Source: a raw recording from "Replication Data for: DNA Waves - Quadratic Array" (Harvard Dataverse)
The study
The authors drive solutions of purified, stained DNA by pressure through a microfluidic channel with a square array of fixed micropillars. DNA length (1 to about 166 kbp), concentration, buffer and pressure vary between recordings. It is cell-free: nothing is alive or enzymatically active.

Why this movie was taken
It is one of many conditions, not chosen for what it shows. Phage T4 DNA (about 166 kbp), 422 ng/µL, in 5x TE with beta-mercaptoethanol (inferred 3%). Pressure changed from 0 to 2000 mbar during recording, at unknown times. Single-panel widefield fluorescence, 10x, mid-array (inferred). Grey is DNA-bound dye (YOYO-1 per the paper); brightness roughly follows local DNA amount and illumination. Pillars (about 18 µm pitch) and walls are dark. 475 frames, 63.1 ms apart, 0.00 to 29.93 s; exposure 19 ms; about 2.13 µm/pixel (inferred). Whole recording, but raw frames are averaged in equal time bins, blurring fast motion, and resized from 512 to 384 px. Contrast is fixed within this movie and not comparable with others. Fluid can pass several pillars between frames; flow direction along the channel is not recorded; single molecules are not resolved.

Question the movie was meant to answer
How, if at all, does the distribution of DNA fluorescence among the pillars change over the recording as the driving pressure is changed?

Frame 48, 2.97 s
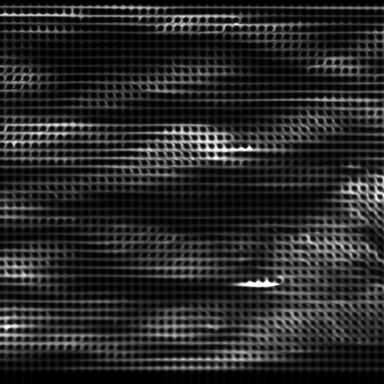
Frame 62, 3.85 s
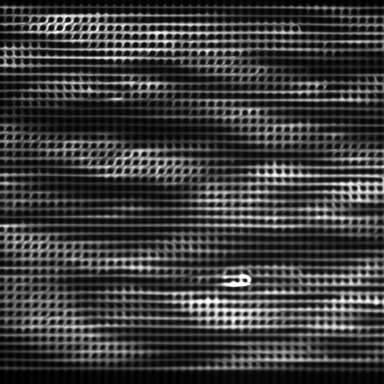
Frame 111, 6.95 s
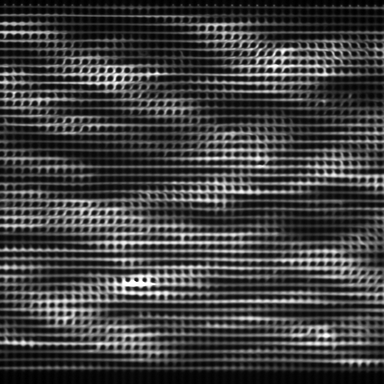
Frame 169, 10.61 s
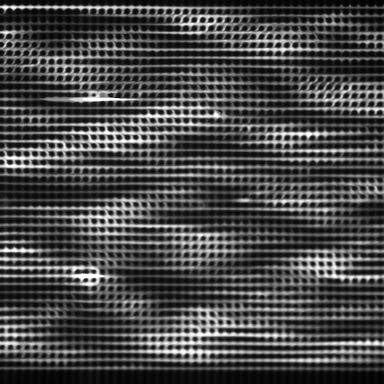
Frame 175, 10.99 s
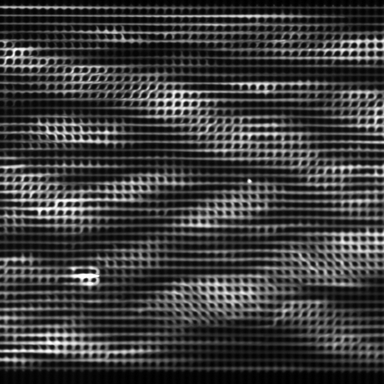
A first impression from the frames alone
Threads inside an oblique band slope opposite to the band, for both leans. Seen: rising bands contain threads that fall to the right, and falling bands contain the mirror image. The relation recurs at both onsets and through sustained flow, and the aggregate caught at 29.93 s lies parallel to its band's threads. Inference: DNA crosses each band instead of following it, so a band is a front where many rows change lanes together. Other work reports two flow directions in square arrays, but a fixed rule tying thread slope to band lean would constrain the mechanism.

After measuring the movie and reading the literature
Threads slope opposite to their DNA-rich bands
When a thick DNA solution was pushed through a grid of tiny pillars in three recordings, DNA-rich stripes slanted one way and the fine threads inside them slanted the other way in 417 of 423 stripe samples, perhaps because the flow bends on entering fluid that resists it more.

Concentrated phage T4 DNA driven through a square pillar array gathers into bright oblique bands. Inside them, DNA forms fine threads running diagonally between pillars. The first reader noticed that threads slope opposite to their band. I measured the two angles separately, and 417 of 423 band regions obey the rule across three movies: 196/196 in the main one, 57/58 and 164/169 in the others. Bands can be sampled more than once. Where both slopes are clear, about 99% of pixels obey, against 53-61% for shuffled frames; 2 of 94 main-movie frames did not. The rule weakens in shallow bands and is close to absent in dark ones. Averaging is not the cause, since the raw movie shows it, and still frames or a still lattice carrying the moving brightness give almost no signal.

The rule starts with the flow. It is absent until 2.27 s, present at 2.33 s, strongest near 2.5 s, and fades from about 19 to 27 s.

That DNA crosses the band is partly supported. Aggregates moving left cross it in 38 of 41 steps in two movies, one climbing row by row, but in only 4 of 7 in the third. These are few aggregates, and rightward steps were left out. A thin front is not supported: bands are several rows wide.

I propose refraction, at about 60%. The decisive tests, local viscosity or velocity and a Newtonian control, cannot be run here, and one prediction, same-lean threads in dark bands, was not confirmed. If DNA-rich fluid resists flow, current entering an oblique band turns towards its normal, which gives the rule. A first-order Darcy calculation from smoothed brightness alone predicts the thread map with r about 0.69 in each movie, against at most 0.05 for mismatched frames and about 0.2 for the envelope control, and beats the local predictors tried. Pre-flow brightness predicts the first moving frame's threads (r 0.59), but this is one start, the match decays within frames, and the second start does not support it. Oblique flow may itself brighten bands, and elastic left/right switching could set or amplify the deflection.

The source paper could not be opened. The nearest paper opened, PMC10893274, reports left/right switching with diagonal streaks, in panels reproduced from the source; PMC10603618 remarks that waves influence flow through higher local viscosity. I found no statement pairing streak slope with wave lean. All three movies share one DNA, concentration and array, so the claim goes no wider. Bead tracking across a band would test it.

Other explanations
1. Elastic two-state switching: flow at each pillar locks left or right, and bands are the resulting domains (about 28%). For: left/right switching and diagonal streaks are reported for these arrays (PMC10893274); the predicted reversal in dark bands was not found. Against: by itself it does not tie thread sign to band lean, and thread slope is graded. Refraction could set the sign and elasticity amplify it. Not separable with these movies.

2. Lane-changing front, the first reader's wording (as a complete account about 7%). Supported in two of three movies: aggregates cross the band. Not supported: a thin front; bands are several rows wide, last at least nine raw frames (0.19 s) and drift slowly. Refraction is a more specific form of this idea.

3. DNA follows the band (about 2%). Against it: the sign rule and 38/41 aggregate steps in two movies; the 4/7 in the third leaves a little room.

4. Image artefact: lattice leakage, time-averaging, excerpting, display (below 1%). Refuted by still frames, the still-lattice-times-envelope control and the raw movie.

5. Passive stretching of bands with no resistance contrast (about 2%). It gives no reason for threads to match pre-flow brightness in the first moving frame, but that is one event.

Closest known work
Nearest opened: PMC10893274 (Ström 2024; most of the text read). Same: quadratic array, DNA waves, diagonal DNA streaks, local flow switching left/right, large-scale pattern linked to microscopic flow. Left as new: the pairing of streak slope with wave lean (417/423 region samples) and the Darcy-map prediction; neither was in the passages read. It used lambda DNA.

PMC10603618 (Beech 2023; opened in part). Same: mirrored waves around circular pillars; it comments that waves are 'no surprise due to the feedback between the flow through the pillar array causing the waves, and the waves influencing the flow by their higher local viscosity'. Closest idea to refraction, but one qualitative sentence with no angle relation or test.

PMC9611613 (Ström 2022; opened at selected passages). Viscoelastic waves in deterministic lateral displacement arrays; nothing on thread angle seen.

De et al. 2017, 'Lane change in flows through pillared microchannels' (seen only as reference 37 of PMC10893274, not opened): a lead that could reduce the novelty.

PMC6368571 (abstract opening only): elastic waves between two obstacles, no band/thread geometry seen.

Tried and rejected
1. Dark-valley reversal, which refraction predicts: apparent in the first pass, but after removing the envelope it nearly vanished and was of the order of the leakage control. Not claimed, and counted against the explanation.
2. Vertical drift of thread domains by cross-correlation: small, affected by the bands' elongated shape, some entries failed numerically; not used. An earlier version of that run printed nothing.
3. Shifting the pre-flow pattern leftward: adds little at the first start (0.61 against 0.59). At the second start opposite-sign shifts do as well by frame 447; that start is not used as support.
4. Tracer test in the 0-1500 mbar movie: 4/7, inconclusive. With stronger threads (|S|>0.12) the counts are 13/14, 3/4 and none.
5. Shallow bands (3-8 deg): weaker rule, 75-79% of pixels.

